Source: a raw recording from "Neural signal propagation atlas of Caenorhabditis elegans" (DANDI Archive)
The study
The authors activate single head neurons of C. elegans one at a time with light while imaging calcium across the head, to measure how activity passes between neurons and compare this with the anatomical wiring.

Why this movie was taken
It is one excerpt from a collection of recordings of 113 wild-type-background animals, not chosen for what it shows. An immobilized, awake young adult (worm 25) expresses nuclear GCaMP6s (brighter with more calcium) and the light-activated actuator GUR-3/PRDX-2 throughout its neurons. Left: fluorescence; small spots are neuronal nuclei, much larger blobs probably are not neurons. Right: dF/F against the first 7 s, orange up, blue down, saturating at ±81%, each frame averaged with the one before; movement gives paired orange and blue edges. A two-photon pulse is aimed at neuron RID at 7.6–8.1 s (ring from 3 s before, red during the pulse); no other pulse is listed. A flash only during the pulse can be artefact. Each frame is a maximum projection of about 25 smoothed planes, so depth is lost; 2 volumes/s, 0–58.99 s. No motion or bleaching correction; scale not recorded; view may be rotated or mirrored.

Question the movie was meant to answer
Does calcium change at the targeted neuron or in other head neurons around the pulse, and if so where, when and in which direction?

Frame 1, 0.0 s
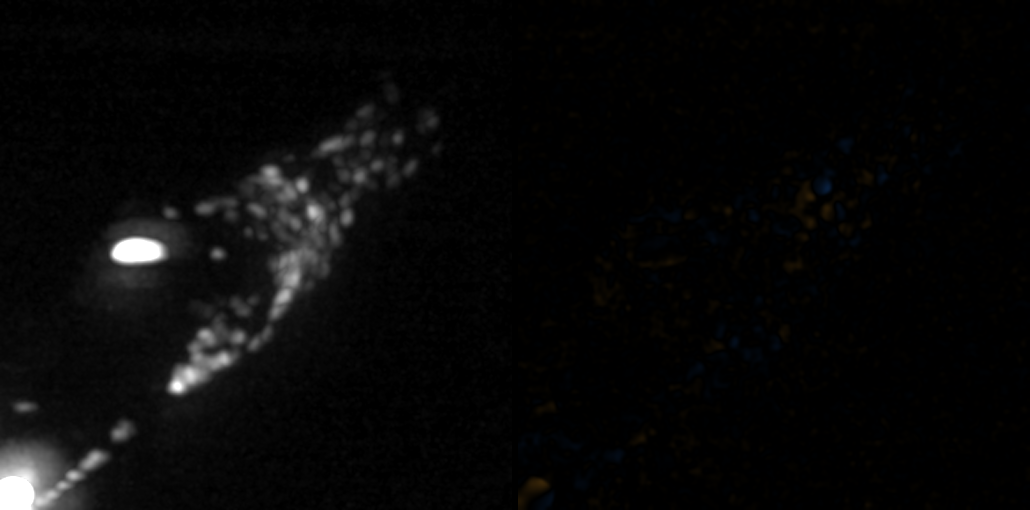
This is the brain of an awake, immobilized young adult *C. elegans*, with the nuclear calcium of most head neurons reported at once by GCaMP6s. The neurons sit in ganglia around the pharynx and the nerve ring, the neuropil where most of their processes meet. The dense nuclei are these ganglia, with the nose probably at the narrow end, and the thin file running the other way probably marks ventral cord motor neurons. The two very bright bodies are probably not neurons.

Head neurons communicate by chemical synapses and gap junctions, and also by neuropeptides that diffuse beyond wired contacts. RID, the coming target, is a single dorsal neuron known from other work to be strongly peptidergic, so its influence may reach cells it does not synapse onto. Light acting on GUR-3/PRDX-2 should depolarize it and let calcium in; nuclear GCaMP follows that with some lag.

No stimulus has been given, and the network is near its resting baseline. Most nuclei differ little from their 7 s mean; one toward the presumed nose is modestly below it while neighbours are slightly above. These could be spontaneous calcium fluctuations, but such closely paired opposite signs also fit slight movement.

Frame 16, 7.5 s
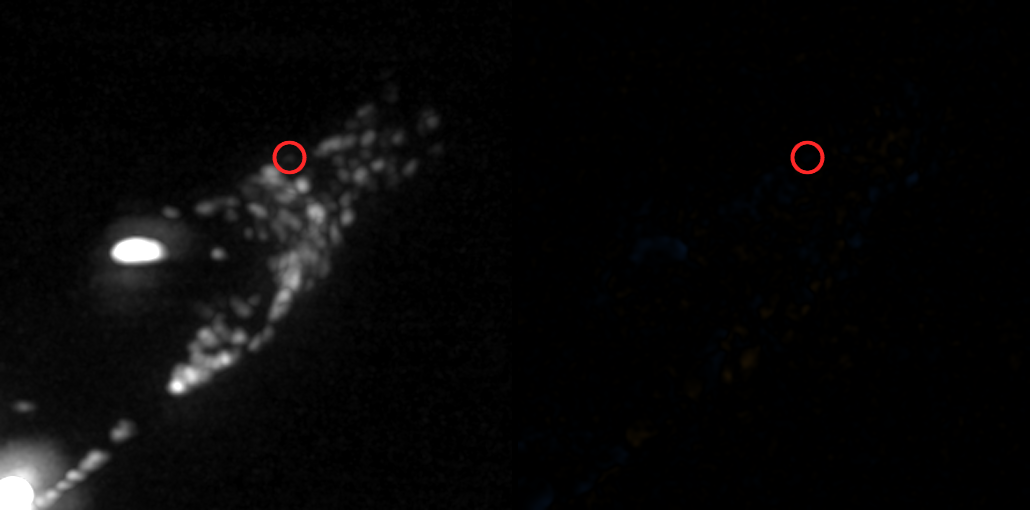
The network stays near its resting calcium level until the stimulus arrives, with no sustained rise or fall in any ganglion. The small differences seen at the start fade within about a second, but return just as strongly at 3.0 s and keep flickering in mixed signs. Many nuclei in different ganglia flicker together, the ventral ganglion and the start of the cord among them. They therefore fit slight movement or uneven depth sampling better than coordinated activity, although small spontaneous calcium fluctuations remain possible.

The target marks RID as a very dim nucleus at the edge of the head ganglia, where the dorsal ganglion should be. This makes that edge dorsal and supports reading the opposite file of nuclei as ventral cord. RID's dimness could mean low resting calcium or little indicator; this signal cannot separate them.

The pulse is only now beginning, and neither RID nor its neighbours has visibly responded. That is expected: GUR-3/PRDX-2 must first depolarize the cell, then calcium must build up in its nucleus. Later change can be judged against this quiet baseline.

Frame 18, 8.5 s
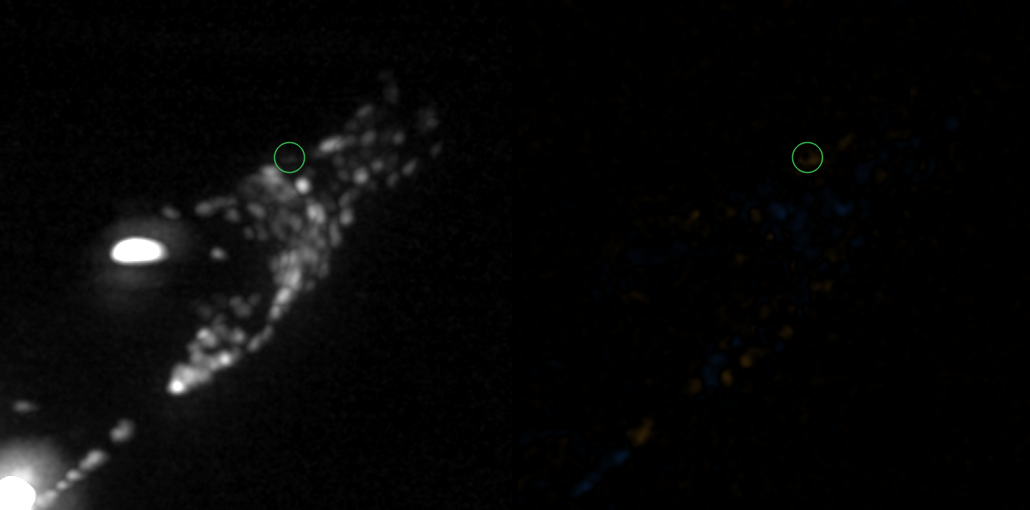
RID shows no calcium uptake that can be separated from the laser itself. At 8.0 s, during the pulse, a brief glow fills the target around the nucleus as well as the nucleus, as scattered stimulus light would; calcium entering one cell should stay in that nucleus and build up over seconds. By 8.5 s RID's own fluorescence is back within its resting range, and the faint increase still left in its dF/F is carried over from averaging with the pulse frame. GUR-3/PRDX-2 could still be depolarizing the cell with the slow nuclear reporter lagging behind, so a rise over the next seconds would be the test.

The rest of the head shows no clear propagated response. Several nuclei in the ganglia below RID are slightly under baseline, which could be early inhibition, spontaneous fluctuation or movement. Along the ventral ganglion and cord, neighbouring increases and decreases are of the kind already present before the pulse, favouring small shifts or uneven sampling over signalling from RID.

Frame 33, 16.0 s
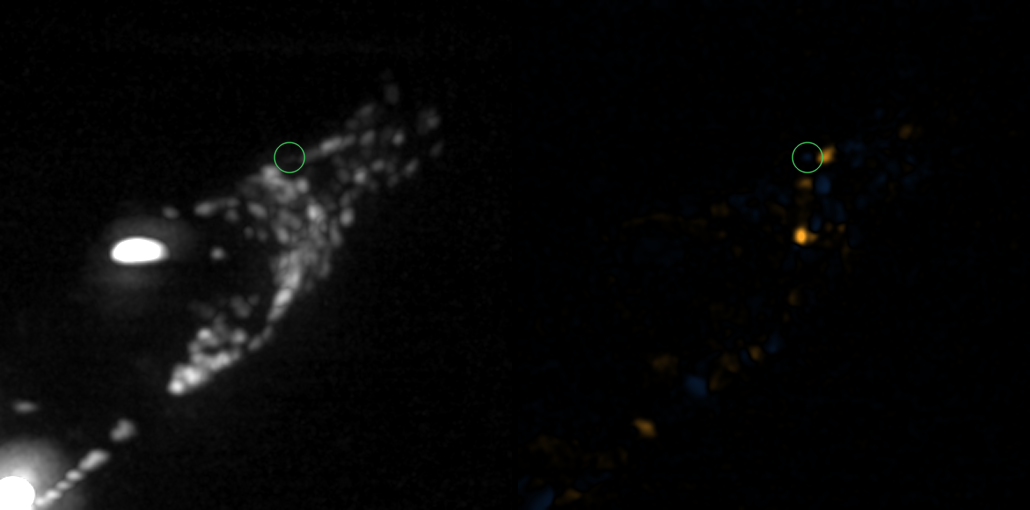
RID loses signal after its pulse instead of gaining it. Its nucleus dims abruptly at 9.0 s, stays near half its resting fluorescence above local background to 12 s, and falls to roughly 40% by 16 s; no other well-resolved nucleus drops as far just after the pulse. The dF/F damps so dim a cell and makes the loss look slight. It is the opposite of the expected depolarization, and could mean lower calcium, indicator bleached by the pulse or a shift in depth.

Two other places brighten progressively. A nucleus deeper in the ganglia below RID rises from about 13 s, probably real calcium entry. A spot just noseward of RID builds from about 14 s; the bright nucleus beside it stays in place, so this is probably a separate dim neuron activating.

Other cells begin to fade over the same seconds, including one at the tailward end of the ventral ganglion and one in the ventral cord. Starting about five seconds after the pulse, these opposite changes could be slow signalling, but a spontaneous change of network state is just as plausible.

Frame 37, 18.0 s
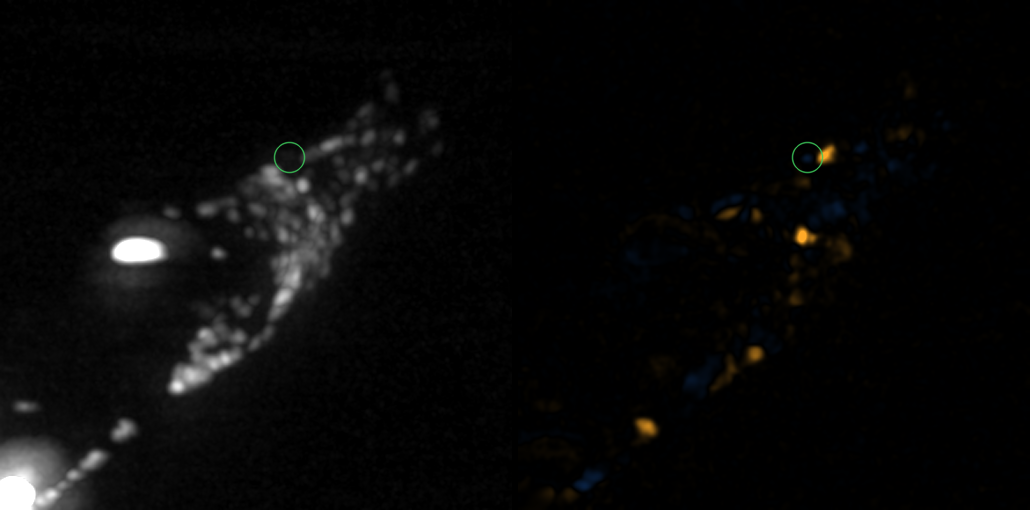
Scattered head neurons are changing calcium in opposite directions. The deep nucleus below RID holds its strong rise, at about two and a half times its resting fluorescence, which supports real, sustained calcium entry. The spot just noseward of RID persists and strengthens.

Two ventral sites also climb: a nucleus in the ventral ganglion, and one at the start of the cord, possibly a motor neuron or a cell of the retrovesicular ganglion. Both keep one sign and grow across the whole nucleus, so activity is likelier for them than movement. Against these, a bright nucleus dorsal and noseward of the deep one, a nucleus at the tailward end of the ventral ganglion and a cord cell have each lost about a fifth to a quarter of their signal, gradually and as whole nuclei. RID itself is now barely above local background.

Striped changes in the cells tailward of RID at 17.5 s still look like tissue shift. Gradual, opposed change in so many cells suggests a shift of network state, perhaps including motor circuits; nothing yet ties it to the pulse.

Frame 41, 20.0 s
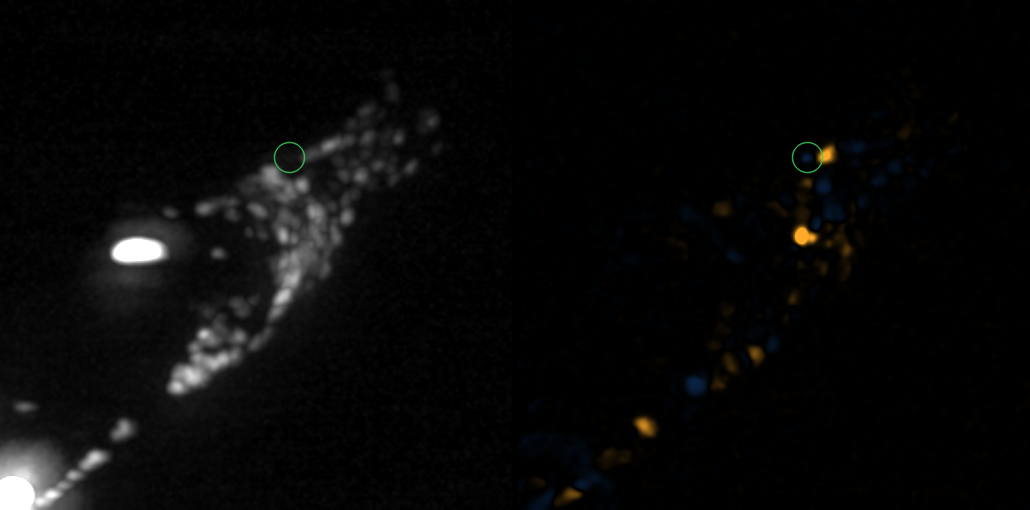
The head neurons continue to split into a rising and a falling group. The deep nucleus below RID is still gaining calcium and its rise reaches the top of the dF/F scale, with a smaller spot beside it staying raised. The start-of-cord and ventral ganglion nuclei sag briefly after 18.5 s, but matching flickers ran through these cells before the pulse, so their underlying slow climb has probably not stopped.

The nucleus at the tailward end of the ventral ganglion falls further below baseline as a compact, whole-nucleus decrease, to about 70% of its resting fluorescence. A bright nucleus dorsal and noseward of the deep one and a cord cell fall in parallel. Such smooth, shared declines fit real loss of calcium better than movement out of place. The striped changes tailward of RID fade within a second, as expected of a passing tissue shift.

RID's nucleus has sunk almost into local background while its noseward neighbour stays bright. RID therefore looks more like a member of the falling group than the source of the rises.

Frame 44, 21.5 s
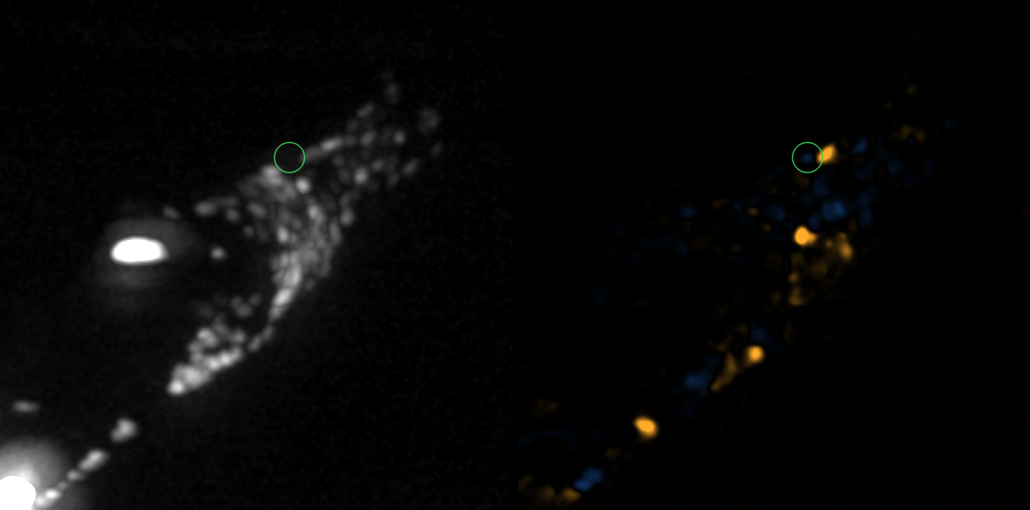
The rising neurons are still gaining calcium. The ventral ganglion nucleus and the start-of-cord nucleus brighten together from 20 s, the latter to near the top of the dF/F scale. Their slow climb over several seconds fits calcium entry, but the step they share does not show coupling, because other nuclei, including falling ones, flicker in the same rhythm.

The deep nucleus below RID stays at the top of the scale, and its fluorescence shows the rise continuing beyond it. A cell on its ventral side brightens gradually, probably newly recruited, while nuclei on its dorsal and noseward side keep fading. Since both changes are smooth and confined to whole nuclei, opposite activity explains them better than a shift. The apparent weakening of the decrease at the tailward end of the ventral ganglion is another flicker over a steady fall.

RID is now indistinguishable from local background, with its noseward neighbour near its highest. In freely moving animals RID is active in forward movement and quiet in reversals (PMC5120884), so a spontaneous switch toward a reversal-like state could silence it; that is a guess here.

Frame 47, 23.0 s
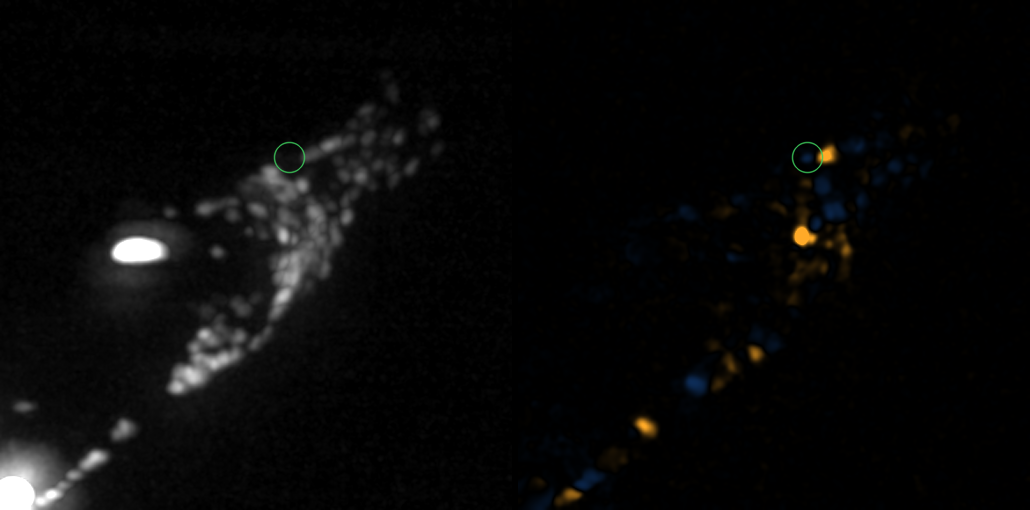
The calcium changes are near their height, with the deep nucleus below RID approaching about four times its resting fluorescence. The dF/F scale saturates and hides this peak, but the fluorescence does not.

The two ventral neurons drop together between 22.0 and 22.5 s, clearly in the ventral ganglion nucleus and less at the start of the cord. Nuclear GCaMP6s usually clears over seconds, and the same quick flicker appears in other nuclei, so a small tissue shift or uneven depth sampling explains the step best. Their slow elevation beneath it still looks like real calcium. The decrease at the tailward end of the ventral ganglion looks compact again at this step, but underneath it deepens steadily, to under two thirds of resting fluorescence, as a neuron losing calcium would.

The raised cells on the ventral side of the deep nucleus persist, and the nuclei dorsal and noseward of it go on fading. RID remains lost in local background and its noseward neighbour high, with no sign of activation by the pulse.

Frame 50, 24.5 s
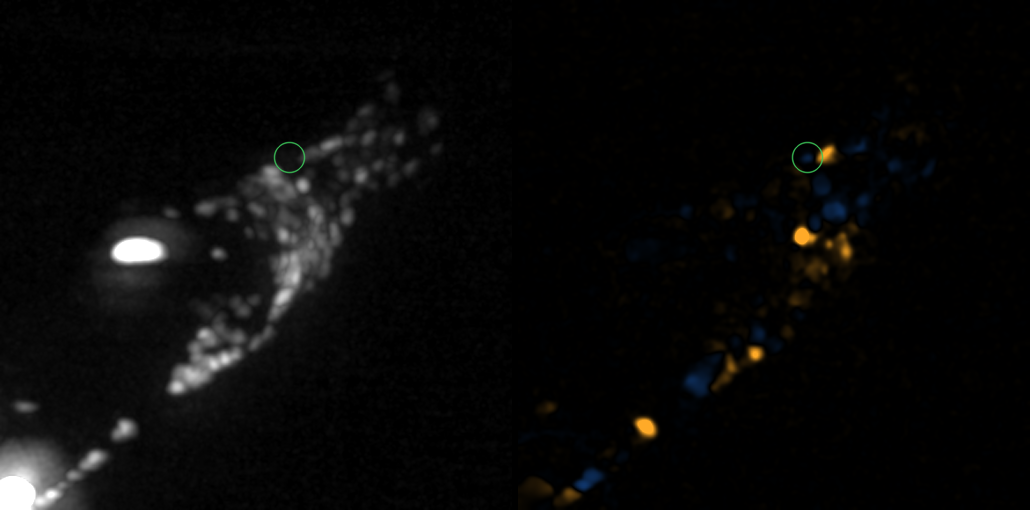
The rising and falling groups both hold near their extremes. The start-of-cord nucleus climbs to the top of the dF/F scale after a pause to 23.5 s, and the ventral ganglion nucleus rises over the same second. This is the last of several quick matching steps; since nuclei that are losing calcium share the rhythm, it says more about movement or sampling than about common input. The slow rise under the steps, to more than twice resting fluorescence in both cells, is the likelier calcium signal.

The decrease at the tailward end of the ventral ganglion spreads against a sharp border with an elongated increase. A shift may shape that edge, but the nucleus as a whole has been fading smoothly for over ten seconds, so loss of calcium remains the better reading of its dimming.

The deep nucleus below RID is at or just past its peak, while one cell on its ventral, noseward side strengthens gradually, probably recruited later. RID stays within local background 16 s after its pulse and its noseward neighbour stays high. A spontaneous network change remains the simplest explanation.

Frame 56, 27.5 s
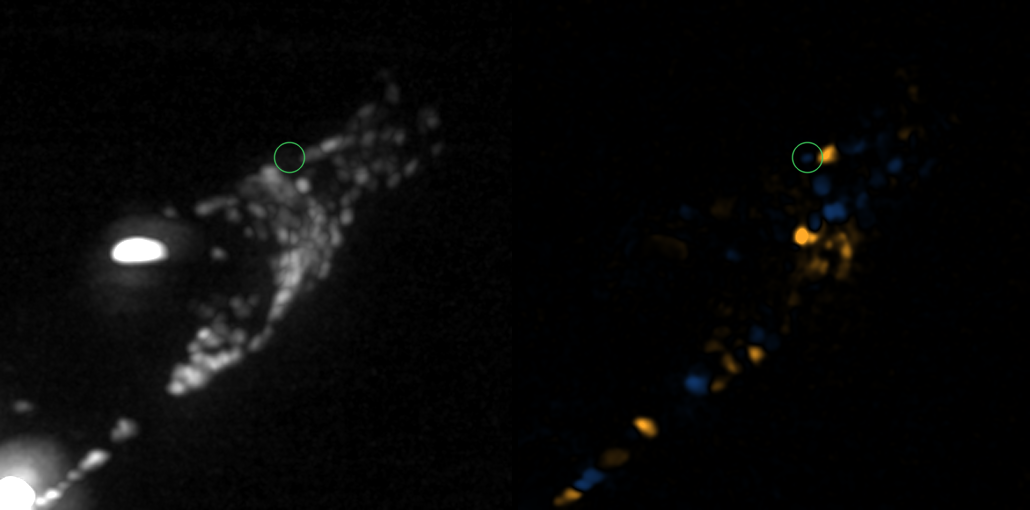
The deep nucleus below RID has begun to lose calcium. It still reads at the top of the saturated dF/F scale, but its fluorescence drops from about four times rest to about two and a half by 27.5 s, so it has probably started to repolarize. The cell on its ventral side, which rose later, is near its own peak at about twice rest, so these neurons do not follow one time course.

The start-of-cord and ventral ganglion nuclei come off their high points. Their half-second drops are too fast for nuclear GCaMP6s clearance and probably include a tissue shift, so the order in which they drop is not informative.

The falling group nears its lowest level. The bright nucleus dorsal and noseward of the deep one, the tailward ventral-ganglion nucleus and a cord cell are all at about 55 to 60% of rest, and several nuclei toward the nose are also reduced. This smooth, shared, whole-nucleus decline is a sustained loss of calcium more than displacement.

RID is still within local background 19 s after its pulse and its noseward neighbour stays high.

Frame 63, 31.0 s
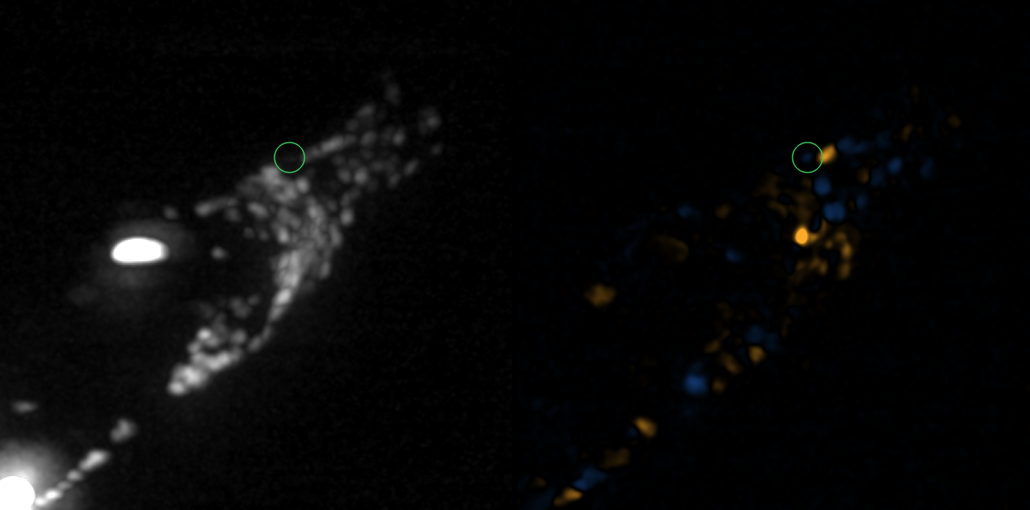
The raised neurons are losing calcium, gradually. The start-of-cord nucleus weakens from about 28 s and the ventral ganglion nucleus mainly from 30.5 s. Decay over several seconds suits nuclear GCaMP6s better than the half-second steps seen before.

The deep nucleus below RID dips and then recovers partly by 31 s, back to the top of the dF/F scale. Its fluorescence is nevertheless only about three quarters of its peak, so this is a partial rebound in a declining cell. The cells on its ventral side are also past their height. In the falling group, the bright nucleus dorsal of it and a cord cell reach their lowest level at about 28 s and start to recover, so both groups turn at nearly the same time, as a change of network state would predict.

A diffuse spot appears by 30 s beside the bright, probably non-neuronal body, without a matching decrease. It lies outside the ganglia, so I suspect non-neuronal tissue moving into the imaged depth.

RID begins to re-emerge faintly from local background, while its noseward neighbour is slowly fading.

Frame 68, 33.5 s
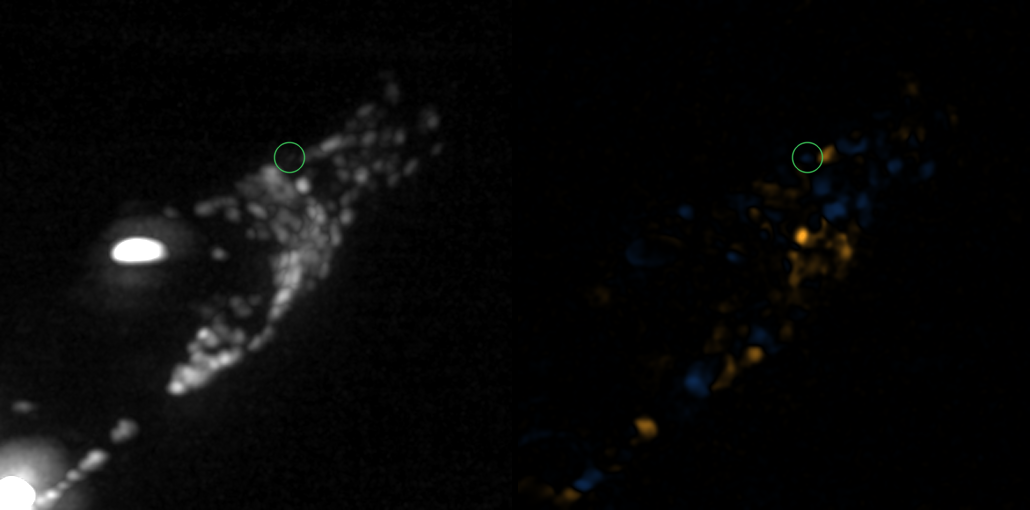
The deep nucleus below RID continues to lose calcium. From about 32.5 s it slips just under the top of the dF/F scale, but its fluorescence is already down to roughly half its peak. The cells on its ventral side merge into a broader raised patch, which is more likely tightly packed nuclei shifting slightly than new recruitment, because the strongest of them is itself declining.

The ventral ganglion and start-of-cord nuclei regain a little by 33.5 s. That gain is the size of the flicker common to many nuclei, and both remain well below their peaks. Meanwhile the bright nucleus dorsal of the deep one and a falling cord cell regain signal steadily, so the two opposed groups are converging toward rest.

The diffuse spot outside the ganglia fades as the bright, probably non-neuronal body changes sign along its edge, favouring tissue movement over calcium.

RID is faintly visible again, at about a third of its resting signal above background, and its noseward neighbour weakens. A nucleus just ventral of RID brightens abruptly at 33.5 s; it has flickered like this since before the pulse, so displacement or sampling is likelier than calcium entry.

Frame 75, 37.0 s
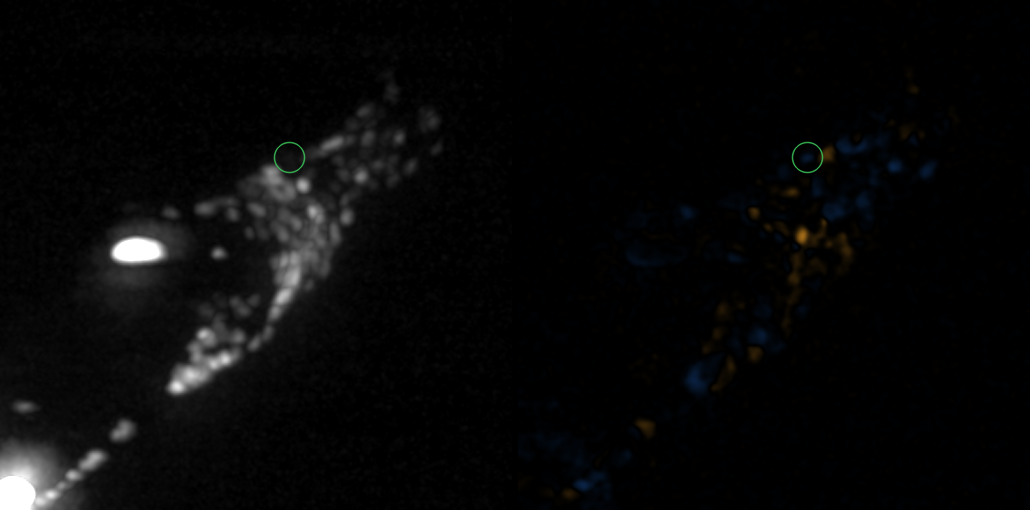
The activity that built up from about 13 s is winding down. The start-of-cord nucleus weakens gradually to 36.5 s, a pace that suits calcium clearance, and the ventral ganglion nucleus drops mainly from 34 to 35 s, then stays weakly raised.

The deep nucleus below RID is down to less than twice its resting fluorescence by 37 s, continuing the decline that began well before it left the top of the dF/F scale. The broad patch on its ventral side breaks into thin strands along the packed nuclei, which looks like shifted edges laid over cells that are also losing calcium. The bright, probably non-neuronal body changes sign along its edge, so some tissue movement continues.

The bright nucleus dorsal of the deep one and the tailward ventral-ganglion nucleus keep recovering, while a nucleus farther toward the nose stays low. The falling group therefore does not recover in step.

The nucleus just ventral of RID is below baseline again by 35 s, as expected of flicker. RID stays at about a third of its resting signal and its noseward neighbour fades, without evidence of activation by the pulse.

